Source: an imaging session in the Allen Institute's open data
# Drinking and waiting in the motor cortex of a mouse that did not get better

For 24 minutes, a mouse could earn water by activating one neuron in its motor cortex. It succeeded on 42% of trials, about as often in the last third as in the first. Rewards came irregularly, with dry spells of up to two and a half minutes, and those spells exposed something that steady success would have hidden.

Nearby neurons divided up the time between rewards. Two fell silent while the mouse drank. One of them came back about a second after the last lick and was unusually active in the next trial. Another cell produced long episodes of activity only after at least 20 seconds without water. During trials, the neuron that controlled the reward burst with no warning from its recorded neighbours, whose response came once the water port began to move. In this small sample of motor cortex, activity said much more about what had just happened to the animal than about what would happen next.

## The circuit and the task

The cells lay 125 micrometres below the surface of primary motor cortex, in upper layer 2/3, in a head-fixed, six-month-old female mouse. Excitatory neurons in this layer combine input from sensory cortex, thalamus and one another, and excite the deeper neurons that carry commands out of the cortex. Here they made the calcium indicator GCaMP6s, which brightens for a second or more after a burst of spikes.

The experimenter outlined 23 targets, imaged about 19 times a second. Two carried nearly the same signal (correlation 0.83) and are counted once, leaving 22 cells. Six of these were almost silent. Their average serves as a measure of background, the glow of the surrounding axons and dendrites. Activity is given as percentage brightening above each cell's slowly changing baseline; on this scale the background averages about 10%.

Each trial began with a tone and the water port out of reach. When one chosen cell, the conditioned neuron, brightened past a threshold, the port stepped towards the mouth. It had ten seconds to arrive, and a lick then released the water. Small flickers also crossed the threshold, so the port took a few stray steps even on missed trials. It followed the neuron after about 0.2 seconds, faster than the average of half a second published for this system (Daie and colleagues, bioRxiv, 2026). The mouse completed 105 trials, and the same cells were followed outside the task, here called rest, for 4 minutes before and in two periods totalling 17 minutes after.

The rig also triggered a blue light for about 2.5 seconds at the end of each trial, starting about two seconds after any reward. This was probably only a masking flash, a visible control light, and it may have continued during the later rest periods. Between those periods lay eight minutes of what appears to be true light stimulation, left out here. The records do not settle this, nor do they say how much training the mouse had had.

## Cells that follow the cycle of drinking and waiting

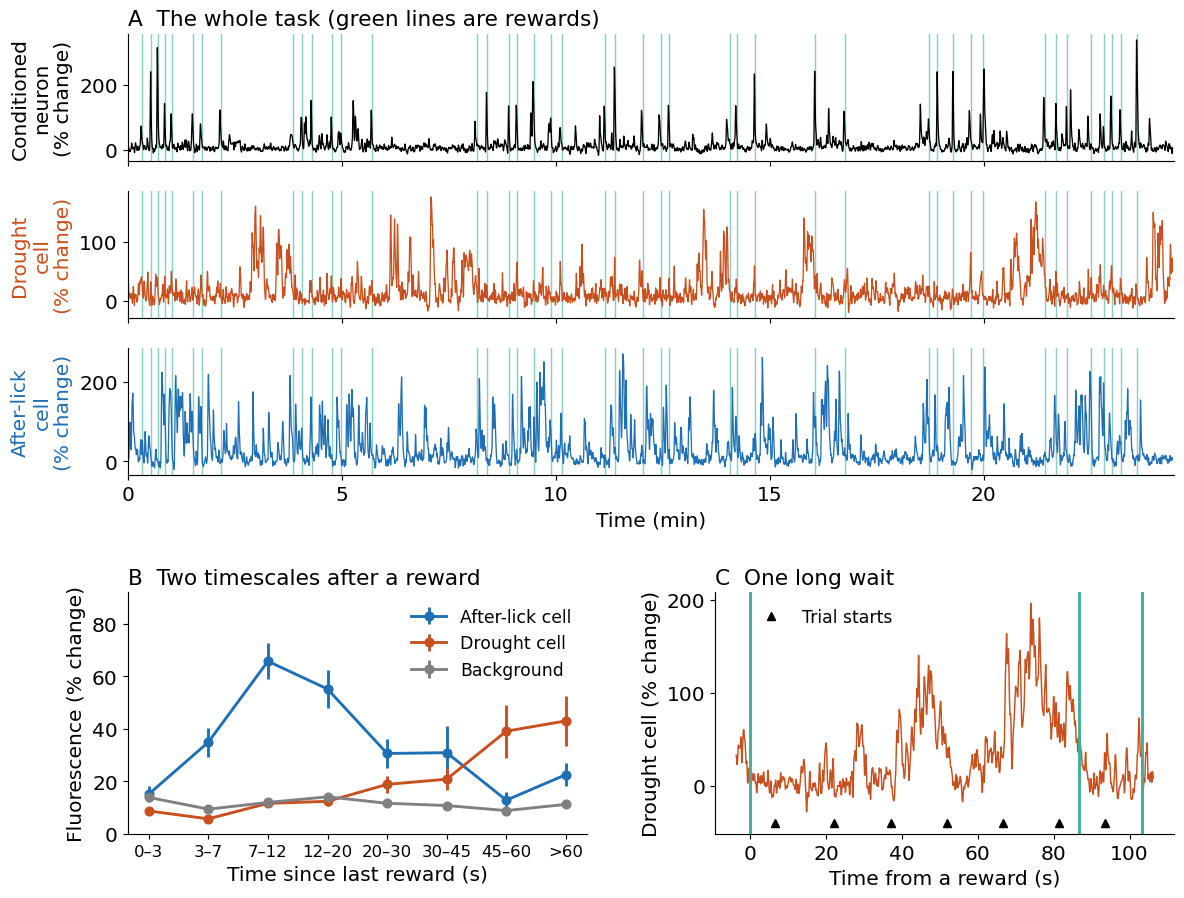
**One neuron came on during long waits for water.** This "drought cell" produced 15 sustained episodes, typically 13 seconds long including brief dips. They began a median of 51 seconds after the last reward and never sooner than 21 seconds, although half of the session fell within 20 seconds of a reward. Ten of them ran through the start of a new trial, so they were not tied to the trial's rhythm.

The cell averaged 10% between 7 and 20 seconds after a reward and 32% beyond 30 seconds. Sliding its activity in time against the rewards almost never gave so large a difference (p < 0.001). The effect was the same in both halves of the session. It also survived allowance for brain motion and for the background, which stayed nearly flat across the wait.

The cell was not a clock, however. It came on in five of the six waits longer than 80 seconds, but had no episode in one that lasted 118 seconds. It had none in the 17 minutes of rest after the task, and one, lasting 22 seconds, before the task had begun. Nor did it announce failure. Of 12 trials that started during an episode, 5 were rewarded, the usual proportion. The conditioned neuron burst only twice during episodes, against eight times expected, but that shortfall weakened under a looser definition of an episode. It is also partly circular, since a quiet conditioned neuron is what causes a drought.

The likeliest explanation is a state that the mouse tends to enter when nothing has happened for a while, such as stillness, a particular posture or lowered arousal. The brain moved about 30% less during episodes than during other long waits (p = 0.02), which points that way. In other tasks, mice pass between engaged and disengaged states that track pupil size and movement (Hulsey and colleagues, Cell Reports, 2024). That this cell reports such a state is a guess, because neither pupil nor posture could be measured here.

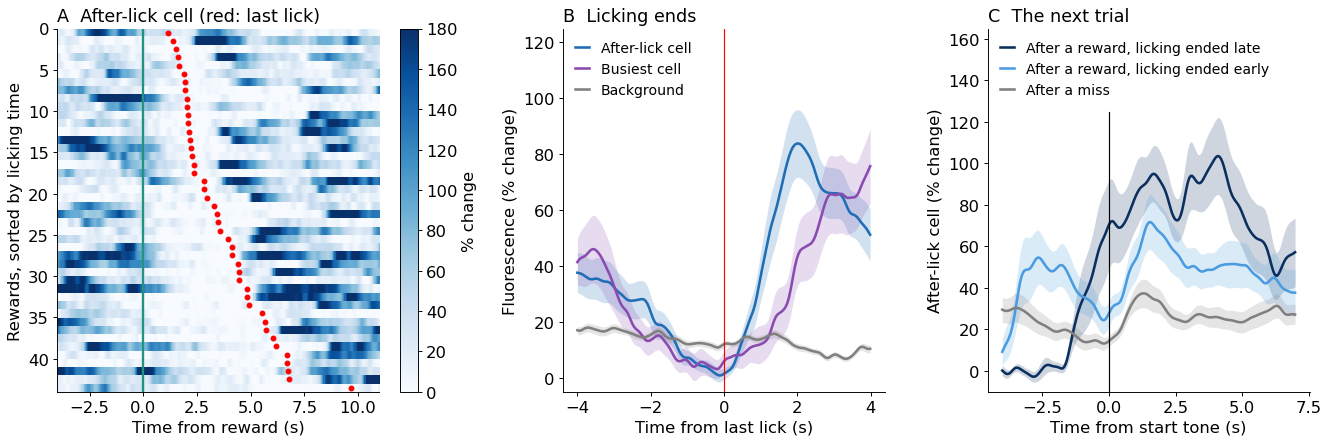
**Two of the most active neurons shut down during drinking, and one marked its end.** The mouse licked about seven times a second and stopped a median of 3.4 seconds after the reward. The busiest cell in the sample fell from 70% a few seconds before the reward to 13% during drinking. A second, the "after-lick cell", fell from 53% to 8%.

Because drinking bouts varied in length, the end of licking can be separated from the time since water arrived. The after-lick cell followed the licking. It rose from 3% in the last second of a bout to 74% between 1 and 2.5 seconds afterwards, and it increased after 38 of the 44 bouts. When bout lengths were swapped among trials, that 71-point rise shrank to 17 points on average, and none of 2,000 swaps matched it. About five seconds after the reward, the cell stood at 1% if the mouse was still licking and at 43% if it had finished.

The port's withdrawal was not needed: a smaller rise, of 49 points, followed the 27 bouts that ended more than three seconds before the next tone. The blue light produced no rise after missed trials, and the background showed no matching rise after licking. Licking did shift the brain by about a micrometre, and allowing for motion and background reduced the overall rebound to 47 points without abolishing it. The busiest cell recovered more slowly, and its changes were harder to separate from motion.

The after-lick cell probably does not stop the licking, since it rose afterwards. Cerebellar Purkinje cells, by comparison, ramp up hundreds of milliseconds before a lick bout ends (Gaffield and colleagues, eLife, 2022). More probably, this cortical neuron is inhibited or loses its drive during drinking and is then recruited by whatever the mouse does next, perhaps swallowing or resettling its paws. It was also active at other times, including rest, so the end of licking is only one of its triggers.

**The last reward carried over into the next trial.** About seven seconds separated a reward from the next tone. In the five seconds after that tone, the after-lick cell averaged 66% if the previous trial had been rewarded and 27% if it had not. A later-responding cell showed a similar difference two to five seconds into the trial, 68% against 28%. Neither carried a detectable trace of the trial before that.

Together, the 21 cells other than the conditioned neuron identified the previous outcome on 76% of held-out trials, where always guessing "miss" would score 58%. Their activity just before the tone did not predict the coming outcome (55% correct, p = 0.3). The mouse's success likewise depended little on its history: 48% after a reward and 38% after a miss (p = 0.4).

This looks like a memory of success, but there are plainer explanations. After a reward, the port has further to withdraw. The later-responding cell seemed to care about that, reaching 50% after near misses, when the port had come most of the way, and 20% after distant ones. The after-lick cell still distinguished rewards from near misses (70% against 37% early in the trial, p = 0.02). Only part of this was the tail of its response to the end of drinking. When licking ended early, the cell fell back to 29% before the tone and then rose again, averaging 52% over the next five seconds. Brain motion alone identified the previous outcome on 70% of trials, as did the cells once motion and background were discounted. The circuit therefore holds information about the last trial, much of which probably reaches it through the state of the body.

## The conditioned neuron and its echo

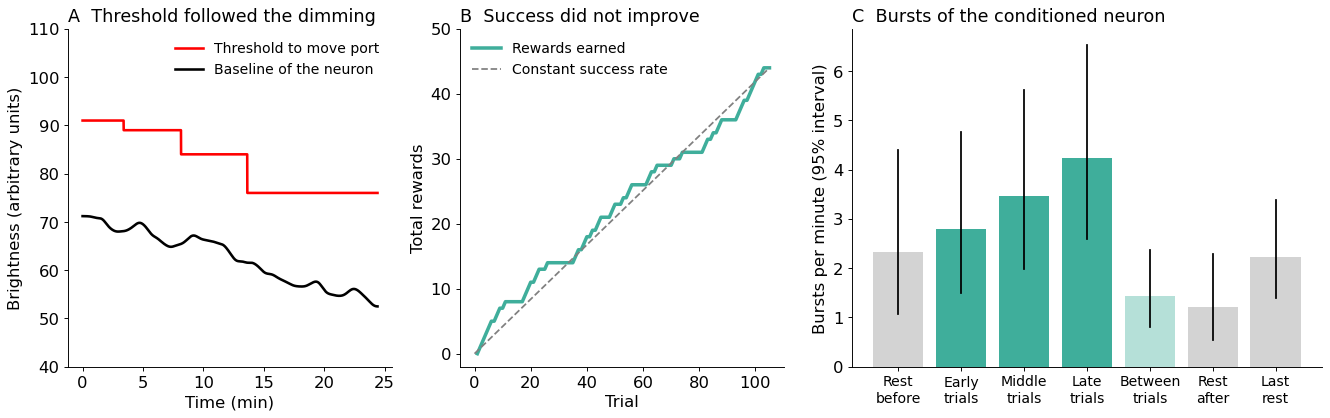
**Rewards came from rare bursts, and success did not improve.** The conditioned neuron produced 64 bursts of at least 60% during the task, with a median size of 134%. One was usually enough. Of 45 trials with a burst in the first nine seconds, 40 were rewarded, compared with 4 of the other 60. The port typically arrived 1.3 seconds after the last burst began. The mouse was evidently following its approach, because the first lick usually landed within a tenth of a second of its arrival.

Successive blocks of 35 trials yielded 14, 15 and 15 rewards. Successful trials took a median of 5.0 seconds and did not shorten. This differs from the usual result in this task, in which success rises within tens of trials and the conditioned neuron's activity roughly doubles (Daie and colleagues, 2026).

Some evidence leaves room for modest learning. While the port was available, the neuron burst 3.4 times a minute, compared with 1.9 across all rest periods (p = 0.009) and 1.4 between trials, which includes drinking. Its rate climbed from 2.8 in the first third of the trials to 4.2 in the last. But that climb could be chance (p = 0.3), and the rate during trials was not reliably above the 2.3 a minute seen at rest beforehand. Over the task as a whole, the neuron burst 2.6 times a minute, not reliably more than at rest (p = 0.1).

The task also changed under the mouse. Every cell dimmed, by a median of 23%, which suggests bleaching or an optical drift. The threshold was lowered three times, roughly keeping pace, yet it still went from about 30% above the neuron's baseline in the first trials to 37% in the last. A small gain in firing could have been cancelled by a slightly harder task. The simplest reading is that the mouse harvested bursts the neuron already tended to make, which came more readily during trials than between them.

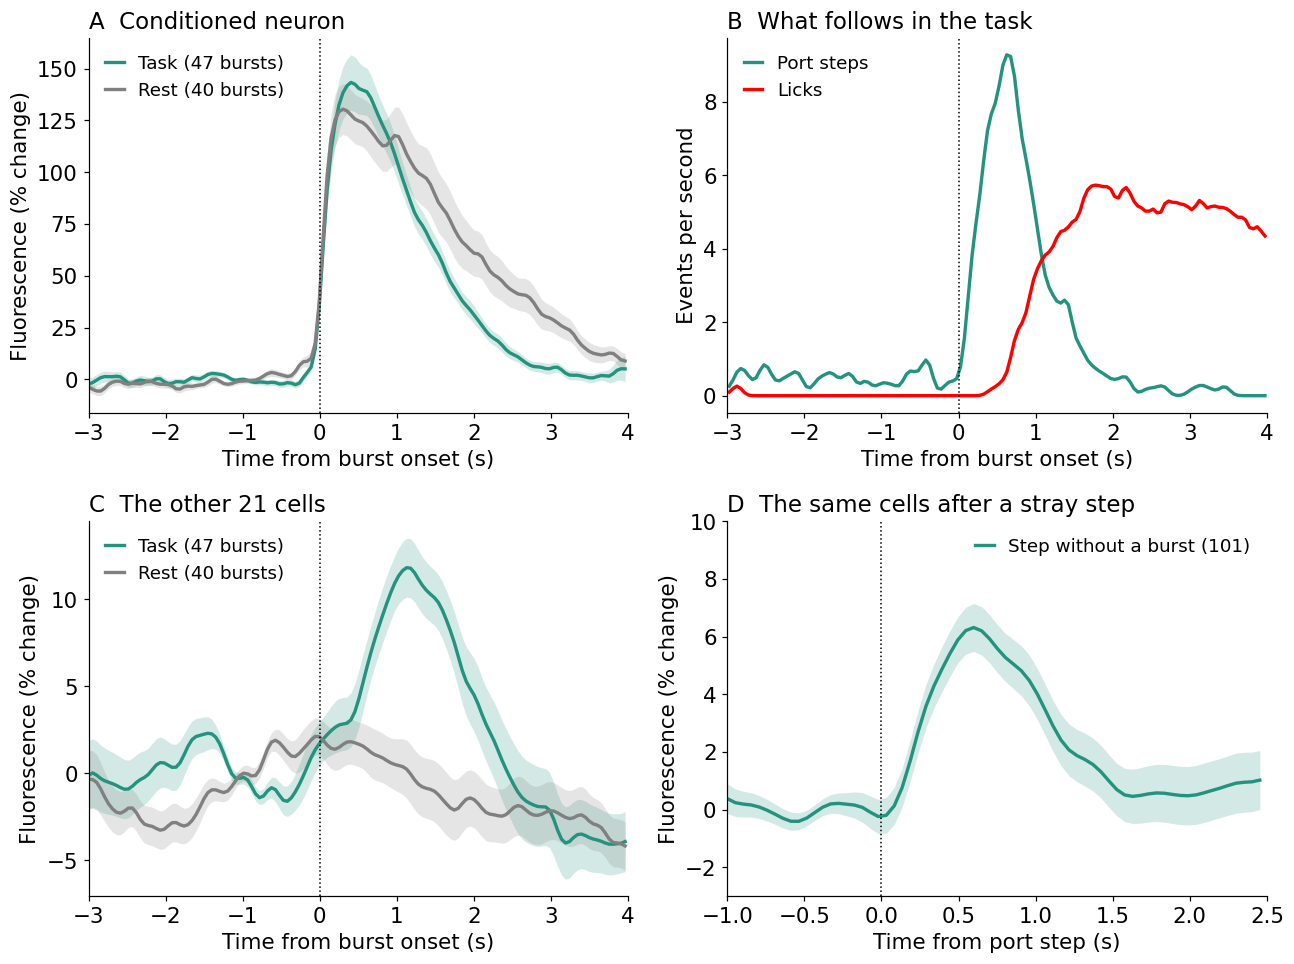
**The neighbours responded to the burst's consequences.** Viewed from the moment of reward, this circuit appears to build towards success: 12 of the other 21 cells brightened in the final second. Viewed from the start of the conditioned neuron's burst, the order becomes clear. In the second before 47 bursts that moved the port, no other cell changed reliably, and neither did the background or the position of the brain. The port took its first step about 0.2 seconds after onset, and the conditioned neuron peaked at 0.4 seconds. The other cells reached half their response at 0.6 seconds and peaked at 1.1 seconds. Seventeen of the 21 brightened, and the group as a whole rose by 10 points.

Rest provides one control. There, 40 bursts of nearly the same size were preceded by a slight field-wide rise (3 points, p = 0.03) but followed by no wave (difference from the task, p < 0.001). Eight bursts between trials, when the port stayed still, produced no rise either. The port's stray steps provide the opposite control: after 101 steps with no burst and no licking, the same cells rose by about 5 points (p < 0.001). The wave after a burst was also present when the tongue had not yet touched the port, so it did not require water.

The wave therefore probably travels through the outside world. The neuron moves the port, the mouse senses the movement and prepares to lick, and sensory and motor signals return to the cortex. Local spread from the conditioned neuron should have worked at rest as well. Much of the wave may lie in incoming axons and dendrites, because the background rose by 11 points and only six cells kept a response once background and motion were discounted. Whatever launches the burst during a trial was not visible in this sample, though it could easily lie among the hundreds of neighbours that were not followed.

## What stayed and what changed

**Most cells kept their response patterns, while the response to trial onset faded.** A typical cell's time course around the tone and the reward correlated at 0.70 between the two halves of the session. Alternate trials, which set a rough ceiling, gave 0.83. Shared signals account for part of this: without background and motion, the values were 0.41 and 0.55. The busiest cell was especially steady (0.94), and the after-lick cell's rebound was 76 points over the first half of the rewards and 67 over the second.

Two things drifted. The background's brief response at trial onset measured 7.8 and 9.4 points in the first two thirds of the session, but only 2.8 in the last (trend, p = 0.002), partly because its level before the tone had risen. That fall is too large to be explained by dimming, and it came with no loss of success. Habituation to the tone and the retreating port, or declining arousal, could produce it. Meanwhile, the later-responding cell's activity on trials after a reward grew from 30% in the first quarter of those trials to 100% in the last, while staying just under 30% after misses. This is one cell noticed after the fact (p = 0.01), but it suggests that responses can change while performance stands still.

**Rest and task shared much of their structure.** Pairs of cells that fluctuated together in the task tended to do so at rest; the two patterns of pairwise correlation matched at 0.78. The match fell to 0.45 without background and motion, and the average correlation between two cells fell from about 0.1 to 0.02. Most shared activity was thus a field-wide signal, with weaker but repeatable partnerships underneath. The task left no clear imprint, since the match was 0.66 for the rest period before it and 0.63 and 0.73 for the two after.

The conditioned neuron had one notable partner at rest. That cell fired within a second of 17 of its 40 bursts, where chance would give 6, and the pairing appeared in all three rest periods. A plausible guess is that the two share an input. During the task, the partner was half as active and joined 7 of 64 bursts, against 4 expected by chance. Once its lower activity is allowed for, these events are too few to show that the pairing itself weakened (p = 0.3).

## What the session suggests

These are 22 hand-picked cells in one mouse. The drought cell and the after-lick cell are single examples, found by looking, and say nothing about how common such neurons are. Small bursts and single spikes would have been missed, and movements other than licking were seen only through their effect on the brain's position.

Within those limits, neighbouring excitatory neurons followed events on very different timescales: about a second for the moving port, ten to twenty seconds for the aftermath of drinking, and a minute for a run of failures. In mice that learn this task, activity between a reward and the next trial changes when drinking ends and predicts performance, and changes in connectivity concentrate in the neurons active at that time (Daie and colleagues, 2026). The after-lick cell has similar timing, but no such predictive signal appeared in this sample. Whether its absence explains the lack of progress is unknown. The session does show that a broad rise in motor cortex activity just before reward can occur without measurable improvement, probably as a response to the port that one neuron has already set in motion.

